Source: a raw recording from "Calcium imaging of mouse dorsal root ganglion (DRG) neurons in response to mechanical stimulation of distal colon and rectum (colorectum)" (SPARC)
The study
The authors remove the mouse colorectum with its spinal nerves and dorsal root ganglia (DRGs), keep them connected in warm Krebs solution, apply mechanical and chemical stimuli to the colorectum, and image the ganglia to find which sensory neurons respond and in which ganglia they lie.

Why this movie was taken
It is one of many recordings, not selected for its content. It shows the L6 DRG of mouse 20200923 (saline group, not explained further). VGLUT2 sensory neurons express the calcium sensor GCaMP6f (brighter when calcium rises); only a small share of a ganglion's neurons serve the colon. The file name indicates graded distension (steps from 15 to 60 mmHg); 'Lyr1' probably means a focal layer. Left: widefield fluorescence, reduced in size. Right: the same field after alignment, showing each spot's rise over baseline relative to its surroundings (black none, white 10%), lightly smoothed in space and time. The right panel hides field-wide changes, and focus shifts, movement or debris can light it up; rings or crescents during shifts are probably dust on the optics. There are 175 frames, one in 7 of 1225, so brief events can be missed. Frame times, stimulus onsets and scale are not recorded; complete recordings in this series last about 30 to 35 s.

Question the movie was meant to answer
Do any neurons in this ganglion change calcium during colorectal distension, and if so which ones and when?

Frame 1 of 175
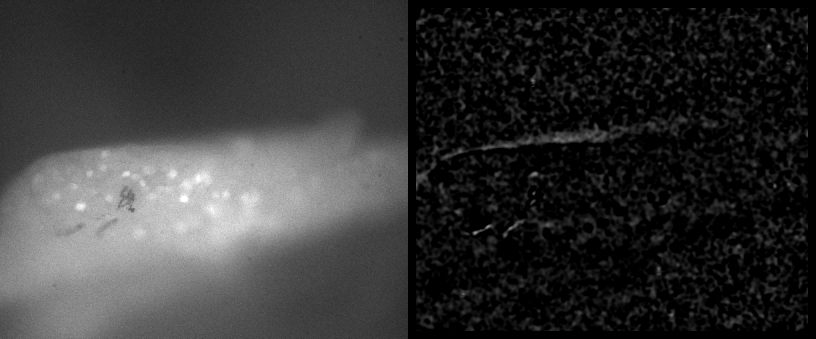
The L6 ganglion holds the cell bodies of sensory neurons, each normally with one axon that splits into a branch toward the periphery and a branch toward the spinal cord. A few of these neurons should supply the colorectum. When the gut wall stretches, mechanically gated channels in their endings depolarise the membrane and trigger spikes, which travel along the nerve to the ganglion. Spikes that invade a cell body open voltage-gated calcium channels, and the calcium that enters brightens GCaMP6f. The fluorescence typically rises quickly and decays over a fraction of a second or longer, so the soma reports firing that began in the gut. Graded distension can separate neurons with low and high pressure thresholds.

For now the ganglion appears to be at rest. Scattered round neurons stand out from the hazy glow of out-of-focus cells and fibres, and the tissue tapers at one end, probably into a root or spinal nerve. Their resting brightness reflects sensor expression and depth as well as calcium, so a bright soma is not necessarily a firing one. No neuron shows a convincing soma-shaped rise: the signals trace the ganglion margin and the edges of dark surface patches, probably pigment or debris, as a slight tissue shift would produce.

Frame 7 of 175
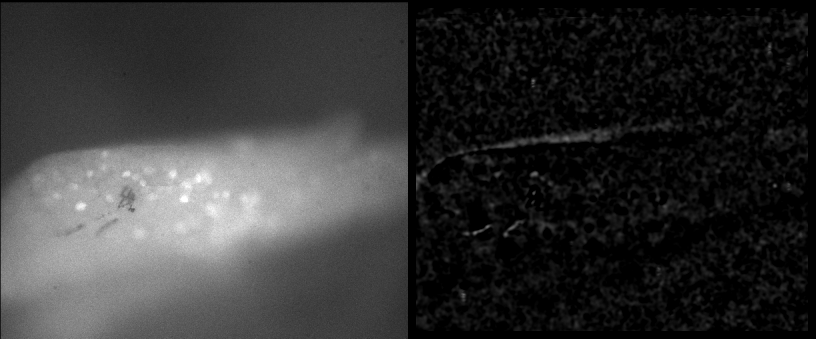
The sensory neurons still appear to be at rest: none brightens and then decays as a soma would after a burst of spikes. One neuron beside the central dark patch carries a faint cap of signal, but it was already there at the start and barely changes. Steady firing could hold calcium slightly raised, yet the cap covers only part of the soma and accompanies equally steady signals along the ganglion margin and dark streaks, so a small displacement from the baseline position is more likely. Faint rims around other somas also suggest a slight shift or focus change, since calcium entering during firing should brighten the whole cell body.

Either the colorectum is not yet distended, or the pressure is too low to recruit the afferents in view. The stimulus is unmarked, so the frames cannot separate these. Isolated spikes may also raise calcium too little, or too briefly, to be caught here.

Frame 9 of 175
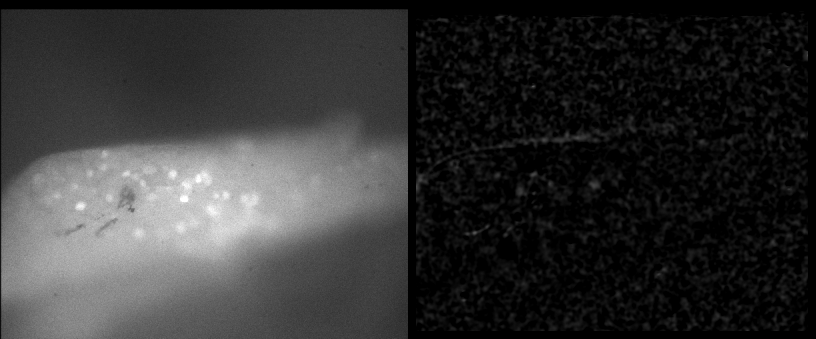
The whole ganglion is pulled away from its starting position, by roughly the width of one soma, and its sensory neurons give at most a first hint of firing. In the raw recording it moves over about half a second, if the recording has the usual length, and the signals along the margin and dark streaks fade together with the cap on the neuron beside the central dark patch. Calcium being cleared from one soma would not dim the margin as well, so that cap came from tissue position. Other distension recordings of this series, including one from another mouse, shift at the same point, so the pull is probably transmitted along the nerve from the first pressure step.

As the shift completes, faint patches about the size of a soma stand out, one on the flank of the dark patch and one among the bright neurons beyond it. Unlike the cap, they look like broad patches rather than rims, so a small calcium rise from a few spikes is possible. They are weak and coincide with the movement, so they do not yet count as responses to distension. A real response should persist or grow on the same cell body while its neighbours stay quiet.

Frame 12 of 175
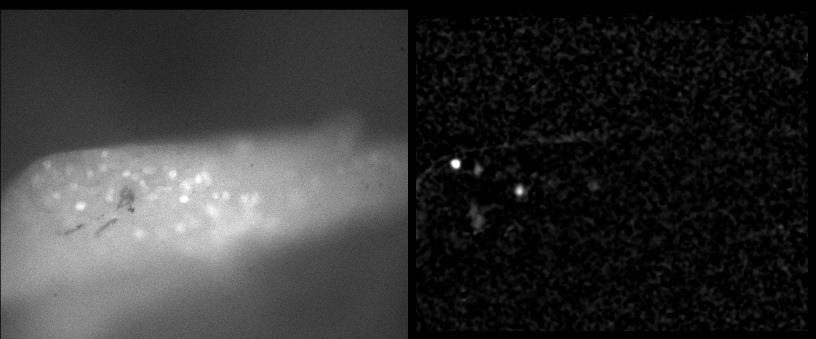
At least three sensory neurons are now firing. The strongest, the first responder, lies beside the margin at the rounded end of the ganglion; another sits on the flank of the central dark patch; a weaker third soma lies between them, next to the first. All three rise together over a few frames, roughly half a second if the recording has the usual length. Each lights up as a compact whole soma, and the first now stands out in the raw fluorescence where it was barely visible before, so GCaMP6f is reporting calcium entry rather than tissue shift. The faint patch on the dark patch's flank, doubted earlier, was probably the onset of that neuron.

A diffuse glow near the dark streaks starts a frame or two later. It could be a deeper, out-of-focus soma, and recordings of this ganglion at other focal layers do show a sharp responding soma at that place.

Onset within a frame or two of the ganglion's shift, while most neighbours stay quiet, points to one shared mechanical input, probably the first pressure step recruiting low-threshold afferents. The pressure itself is unmarked, so that remains an inference.

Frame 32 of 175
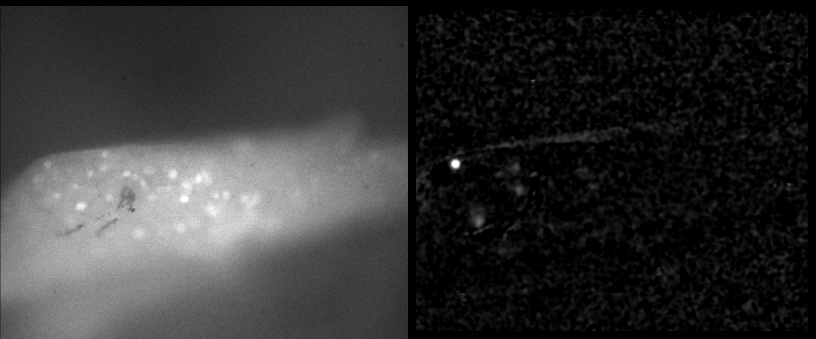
The responding neurons now part ways, which suggests different firing patterns under one held load. The first responder stays bright throughout, about 3.5 to 4 s if the recording has the usual length. GCaMP6f normally dims within a second or so once spiking stops, so this cell is probably still firing, as a slowly adapting stretch afferent would. Its displayed signal sits at the ceiling, but the raw fluorescence also holds nearly flat, about 20% above rest.

The third soma beside it does the opposite: it fades to baseline within about a second, as calcium would after one short burst at the onset. The neuron beside the dark patch fades over about 2 s, brightens again about a second later, then dims. The margin signal is weak during that second rise, so a fresh burst is more likely than movement. These two may adapt quickly or sit near threshold.

The ganglion stays displaced until the last frame of the interval, when it starts to move back, so the load was probably held while these differences developed. The glow by the dark streaks becomes more compact and persists, as a deeper active soma would. A fainter broad patch between the flank neuron and the margin also rises, perhaps another out-of-focus cell.

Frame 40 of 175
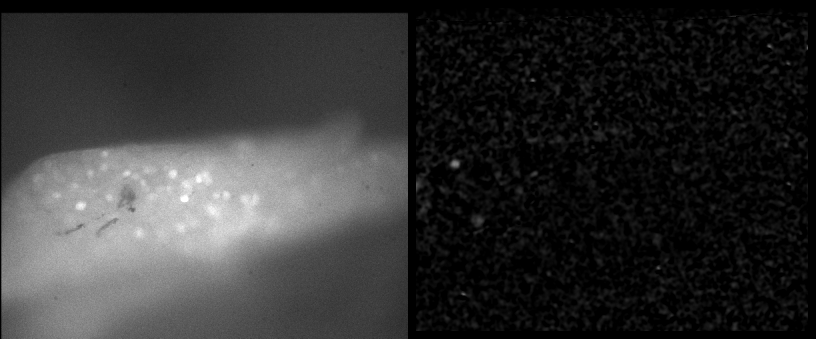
The first responder has now stopped firing or slowed sharply. Its signal leaves the display ceiling and falls to less than half over about a second, and the soma fades in the raw fluorescence too. The fall begins just as the ganglion moves back toward its starting position, bringing back the margin signal, so pressure has probably been released and the stretch drive removed. It then continues while the margin signal is steady, so it reflects calcium being cleared, probably by membrane and ER pumps, rather than tissue movement. This pace is typical of GCaMP6f after a spike train ends. The remaining glow could be residual calcium or sparse firing.

The neuron beside the dark patch rises weakly once more, then fades to about a third of that peak over the same period. A shared decline after a shared movement fits unloading better than separate adaptation in each ending.

At the end the ganglion is pulled out again and the margin and streak-edge signals vanish together, yet a dim, compact glow remains near the streaks. This strengthens the case that a deeper soma, rather than displaced edges, produces it.

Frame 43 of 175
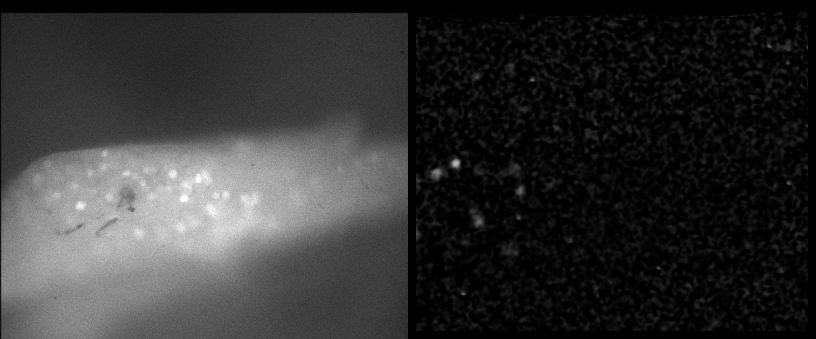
The sensory neurons are being recruited again, and this second shared burst brings in a new cell. The first responder had not returned to baseline when its calcium turned upward. A neuron on its other side, nearest the rounded end, climbs quickly from almost nothing within about half a second, if the recording has the usual length. It is not the weak third soma of the first episode, which lies on the side toward the dark patch and shows only a slight rise. The neuron beside the dark patch rises too.

The ganglion had just been pulled away from its resting position again, a little farther than the first time. The rises follow by a frame or two and are compact, while the margin stays dark, so calcium entry explains them better than movement.

The glow by the streaks brightens too, as a deeper soma in the same burst would. Fainter patches remain doubtful, because similar ones appear outside the tissue.

Recruitment of an extra cell after a larger displacement fits a higher pressure step reaching a less sensitive afferent. Muscle contraction is less likely if nifedipine was in the bath, as in an earlier study of this preparation (PMC6513768).

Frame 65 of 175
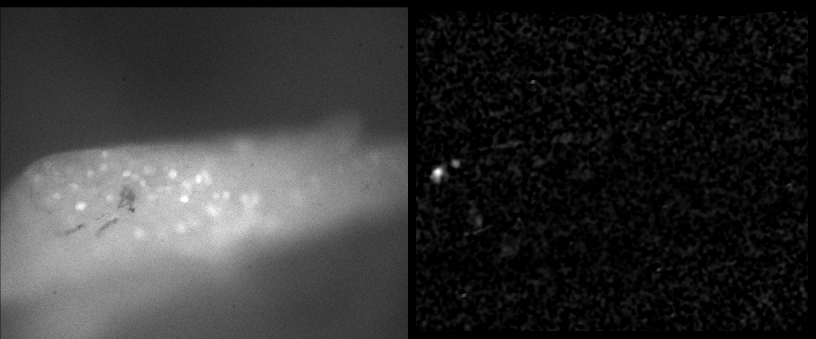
The second episode has become sustained, and the responding neurons have exchanged roles. The newcomer nearest the rounded end, the main neuron from here on, climbs to near the display ceiling within about a second and stays there for most of the roughly 4 s interval, if the recording has the usual length. It is probably firing tonically, as a slowly adapting stretch afferent would, although it was nearly silent in the first episode. The first responder, its close neighbour, held a plateau then but now dims, brightens and dims again, suggesting separate short bursts. Scattered light from the main neuron cannot explain this, because that cell stays steadily bright.

The third soma, on the close neighbour's other side, flashes three times about 1.3 s apart, and the neuron beside the dark patch flickers too, so both are weakly driven. The ganglion stays displaced almost to the end, so the load was probably steady. The bursts may reflect firing near threshold, and the close neighbour's weaker response suggests it was still adapted from the first stretch.

The deeper glow by the streaks persists. It fades as the margin signal returns and the ganglion moves back, which fits release of the stretch, though movement may add to its fall.

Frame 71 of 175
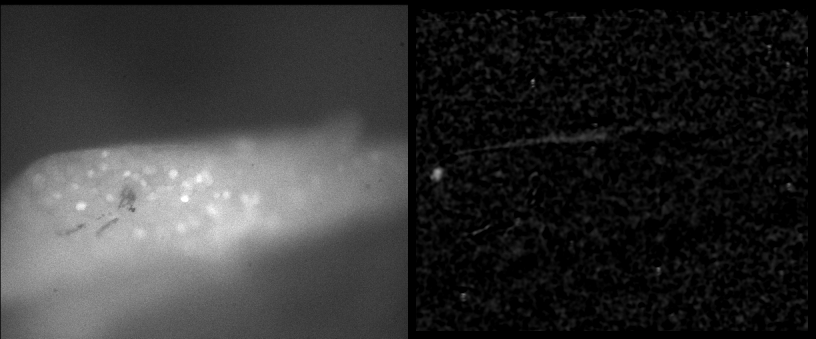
The second episode is winding down in the two neurons near the rounded end. The main neuron loses more than a third of its signal over about a second, if the recording has the usual length, yet is still well above baseline at the end. Its close neighbour fades to noise over the same period, probably because a few spikes had left less calcium to clear. Both have probably stopped firing or slowed.

The ganglion has moved back toward its starting position, since its margin brightens and a cap reappears on a soma beside the dark patch, as in the opening frames. The first episode ended with the same movement, so a pressure drop that unloads all the endings is the likeliest cause, although adaptation in each could contribute. Movement may also hasten the neighbour's loss, as it lies close to the margin. The main neuron dims as a whole soma rather than to a rim, which favours calcium clearance. The deeper glow by the streaks fades as well, as it should if its soma is also unloaded, but movement leaves its cause uncertain.

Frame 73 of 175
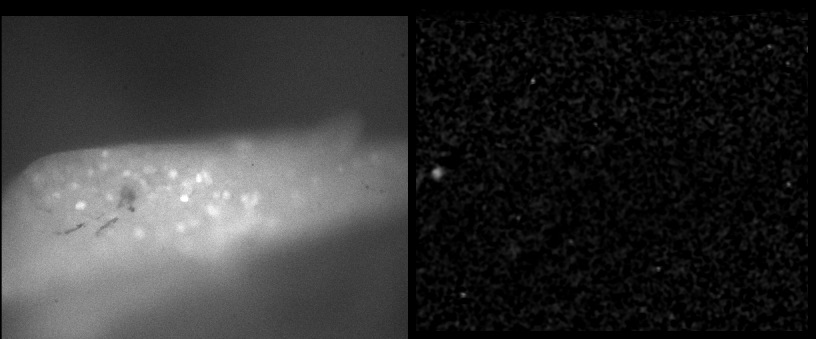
The main neuron near the rounded end still holds raised calcium while the other responders stay quiet. Its signal survives as a compact soma, little or only slightly dimmer over about 0.4 s if the recording has the usual length. That is slower than its preceding fall, so clearance may be reaching its slow tail or sparse spikes may be topping calcium up; so short an interval cannot separate these.

The ganglion moves again at the end: the margin and streak-edge signals disappear while the central dark patch blurs and the streaks sharpen. This neuron's persistence through that change supports a genuine calcium signal. Its close neighbour does not reappear once the margin clears, which makes calcium clearance the likelier reason for its earlier loss. The deeper glow by the streaks also stays near noise, weakly favouring the end of firing there, although the focus change could hide a dim soma. No new neuron is recruited.

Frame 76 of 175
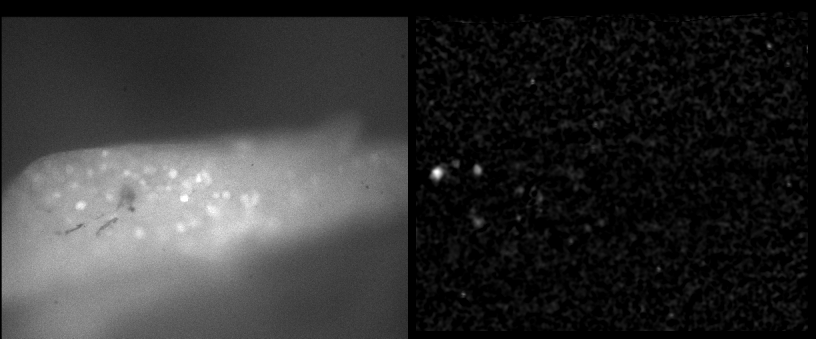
A third shared burst of firing is starting. The main neuron near the rounded end turns upward before its calcium has reached baseline, climbing from about half to most of the display ceiling in about half a second, if the recording has the usual length. New spikes must be adding calcium faster than pumps remove it.

Its close neighbour reappears faintly, while the third soma, farther toward the dark patch, emerges from noise and strengthens fastest. It fired briefly in both earlier episodes, so this is a known responder joining again. The deeper glow by the streaks also returns, supporting an active soma there, and the neuron on the dark patch's flank brightens weakly.

The ganglion was pulled away from rest just before these rises, as before the first two bursts and somewhat farther. The faint outlines around the dark patch show that it also changed focus slightly, but the margin is quiet and the rises are compact, so movement explains them poorly.

Repeated recruitment of largely the same cells, each time a frame or two after the ganglion is tugged, fits a common mechanical input, most simply another and stronger pressure step. The pressure itself is not visible.

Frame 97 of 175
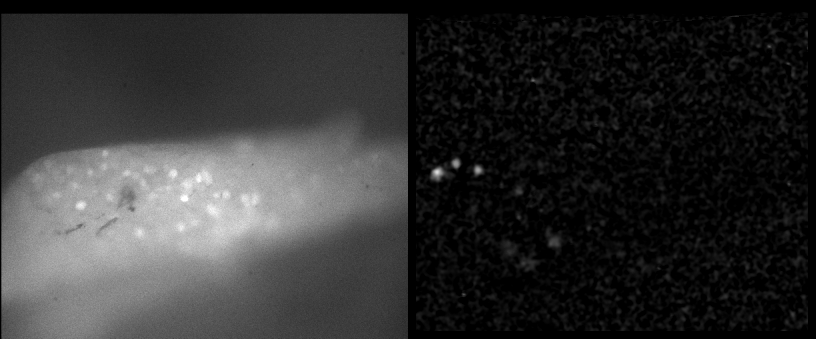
The third episode recruits one neuron far more strongly than before, while its neighbours keep their own firing patterns. The third soma, farther toward the dark patch, which gave only short weak bursts in the first two episodes, climbs to near the display ceiling within about half a second and peaks about a second into the interval (if the recording has the usual length). It then declines with two or three clear rebounds, so firing probably continues in bursts as the response adapts. The main neuron stays bright, dimming only at the end. The ganglion remains displaced almost throughout, farther than in the earlier episodes, so a higher pressure step driving a less sensitive ending would fit, but no pressure is visible.

The close neighbour again comes and goes, then is clearly brighter as the main neuron declines, so it probably fires separate bursts rather than borrowing scattered light. The neuron beside the dark patch shows a few weak flickers.

The deeper glow near the streaks fades midway, while broader patches appear beyond the streaks, and another late near a visible soma. They could be deep, out-of-focus neurons, but a focus change cannot be excluded.

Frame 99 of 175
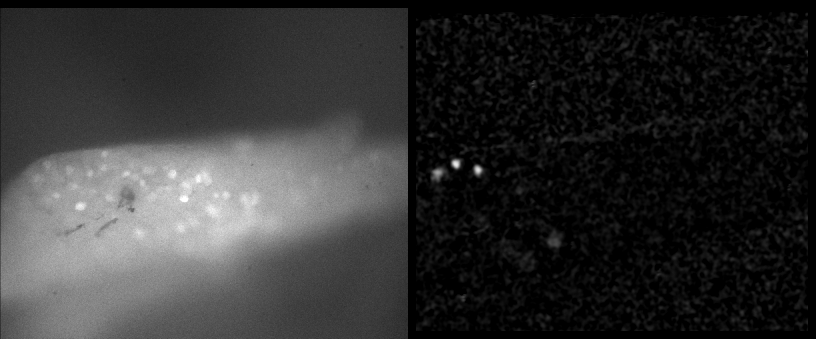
The active neurons diverge further: two fire again as the main neuron slows. Over about 0.4 s, if the recording has the usual length, the close neighbour and the third soma, farther toward the dark patch, both brighten stepwise as compact cell bodies, so new spikes are probably adding calcium. The main neuron, nearest the rounded end, dims steadily, as clearance outpaces entry. Scattered light from it cannot explain its neighbours' rise.

The ganglion is already moving back toward its resting position, with a faint margin line at the end, so pressure is probably being released. That suits the main neuron's decline. The two rises began slightly before the movement and continue through it, so they may be late bursts of the stretch response or a discharge as the wall unloads. Either way, the endings do not follow a single tension in the same direction; they probably sit in different parts of the wall or adapt at different rates.

The broad patches beyond the streaks weaken, and the one near a visible soma persists; focus change or calcium clearance could explain the weakening.

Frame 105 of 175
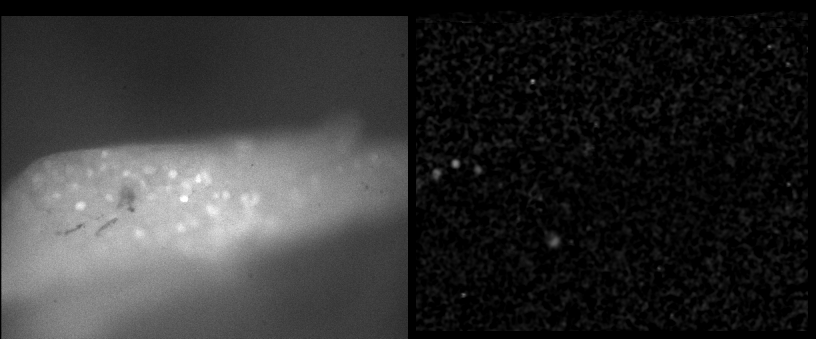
The three neurons near the rounded end are now winding down together, ending the third episode. The soma farther toward the dark patch starts falling first. The close neighbour holds its peak a frame or two longer before declining, and the main neuron, already dim, loses signal more gradually. Over about 1.1 s (if the recording has the usual length) all three become faint but stay compact, as expected if spiking has stopped or slowed and pumps are clearing calcium. The renewed bursts were therefore brief. Falling wall tension could now be reaching all three endings, though adaptation in each would look similar.

The patch near a visible soma behaves differently: it persists throughout and looks slightly brighter and more compact at the end. This strengthens the case for a separate active neuron, probably out of focus, but the margin signal vanishes in that last frame, so movement may have sharpened it. The broad patches beyond the streaks fade to noise and remain unconfirmed.

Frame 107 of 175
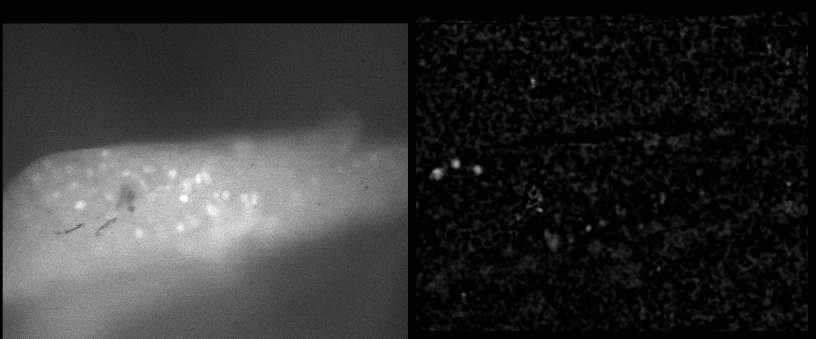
A fourth shared burst seems to be starting in the three neurons near the rounded end, before any has fully returned to baseline. The main neuron turns from dim to clearly bright and the soma farther toward the dark patch also strengthens, so new spikes are probably adding calcium faster than pumps clear it. The close neighbour, the brightest of the three at first, changes little; it may be receiving just enough spikes to offset clearance.

The ganglion moves at the same time, outlining the dark patch and lighting small spots among other somas. That displacement appears one frame before most of the calcium rise and then holds fairly steady, so it does not readily explain the compact brightening. As at the third onset, gut wall movement might both tug the nerve and excite the endings, but the gut is not visible.

The patch near a visible soma turns dimmer and ragged with the shift, weakening the case for a separate active neuron there.

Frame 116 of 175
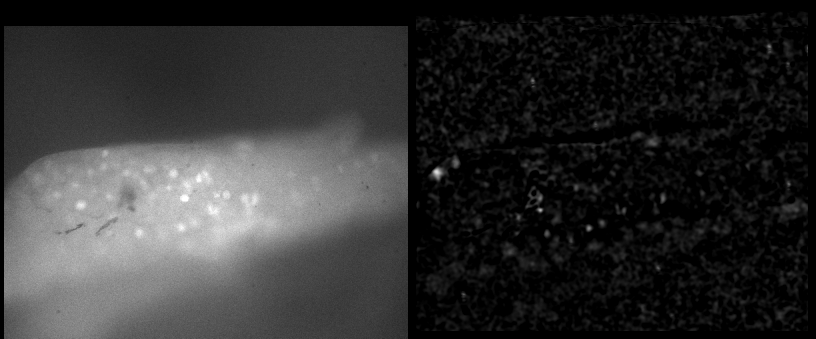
The fourth episode splits into one sustained response and several brief ones. The main neuron climbs to near the display ceiling within about 0.5 s, if the recording has the usual length, and stays bright, losing about a quarter of its signal by the end. It is probably firing tonically again with slow adaptation. The third soma, farther toward the dark patch, fades to noise over a little more than a second, and the close neighbour falls to about a third of its peak. That pace suits calcium clearance after a short burst. The deeper glow by the streaks also rises and falls, in step with the burst, as a responding soma would.

The ganglion stays displaced, farther than in any earlier episode, so the load was probably held while these cells fell silent. Faster adaptation or reduced responsiveness in their endings is therefore likelier than a loss of wall tension. The third soma's brief response contrasts with its strong, slow fade in the third episode, so it is not recruited ever more strongly.

The neighbour brightens at the end, probably a new burst. The patch near a visible soma breaks into small spots and remains unconfirmed.

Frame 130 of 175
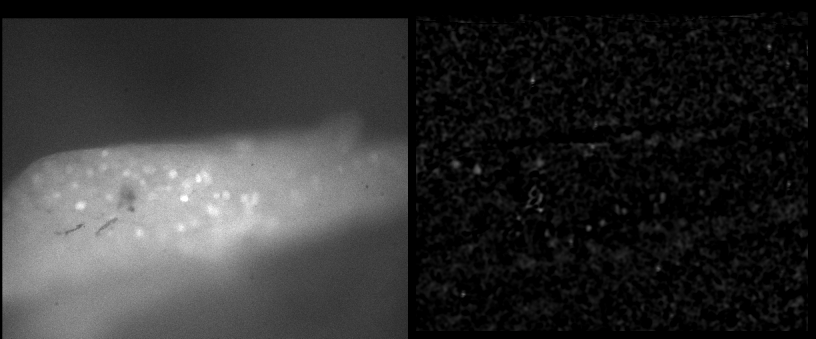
The fourth episode ends in the main neuron while its two neighbours fire again at different times. The main neuron holds its signal briefly, then declines nearly to noise over about 2 s, if the recording has the usual length. That is slower than GCaMP6f clearance alone usually is, and the ganglion stays displaced until the last frame, so its firing probably tapered off by adaptation under a held load. The close neighbour brightens, fades to noise, then reappears late. Between its two bursts, the third soma, farther toward the dark patch, rises, peaks and starts to fade.

These alternating peaks are compact while the margin and dark-patch outlines stay fairly steady, so neither movement nor scattered light from the main neuron explains them. Separate receptive fields, or different thresholds and adaptation, would fit better than one uniform drive.

A weak spot becomes brighter and more compact between the dark patch and the margin. It lies several soma widths from the neuron on the patch's flank, so it is another possible cell, but nearby edge signals leave doubt. The ganglion moves back in the last frame as the small spots among other somas dim, so those were probably displacement and the pressure was probably released.

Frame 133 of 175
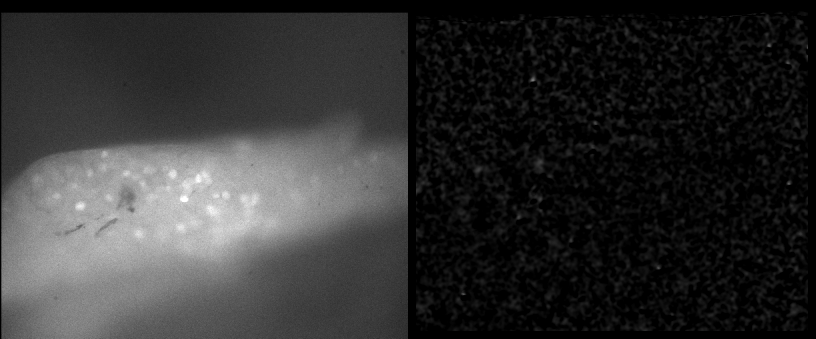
The fourth episode is dying out in the neurons near the rounded end as the ganglion moves back toward its resting position, so pressure has probably been released. The close neighbour fades to noise within about half a second, if the recording has the usual length, so its late burst was short. The third soma, farther toward the dark patch, follows more gradually and leaves only a faint trace, as expected when a few spikes stop and calcium is cleared. The main neuron stays near noise.

The spot between the dark patch and the margin instead becomes more compact, holds for a frame or two, then dims somewhat. It peaks as the margin and other edge signals fade, which favours calcium entry in a separate, weakly active neuron over displacement. The ganglion is settling at the same time, however, so refocusing could have sharpened it. The neuron on the dark patch's flank stays silent.

The small spots among other somas fade with the movement, supporting their reading as displacement. Loss of wall tension explains the shared quieting best, though the main neuron had already faded before the release.

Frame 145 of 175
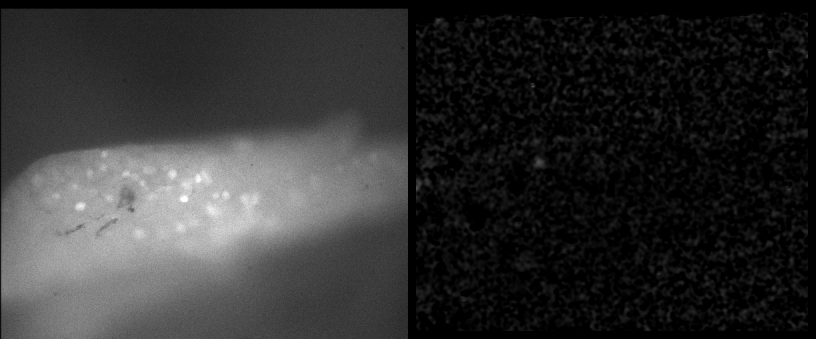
A separate faint neuron, between the central dark patch and the margin, has probably entered a weak, sustained bout of firing while the three neurons near the rounded end stay quiet. After its dip, its soma recovers over about a second, if the recording has the usual length, then holds at a modest level to the end. GCaMP6f would have dimmed by then after one short burst, so sparse continuing spikes are likely. The edge signals around the dark patch fade as this soma-sized patch strengthens, and nothing comparable changes around it, which argues against displacement, although a lasting focus change could still contribute. The neuron on the dark patch's flank, which answered the first stretch, stays silent, so this is not that cell refiring.

The third soma, farther toward the dark patch, gradually loses its last trace, and none of the three begins a fifth burst. The ganglion drifts slowly back toward rest without a new tug, so no further pressure step is likely. The faint neuron may sense the relaxing wall, continue firing after the stretch, or be spontaneously active.

Ragged patches near the rounded end's margin late on look more like tissue movement than a main-neuron response.

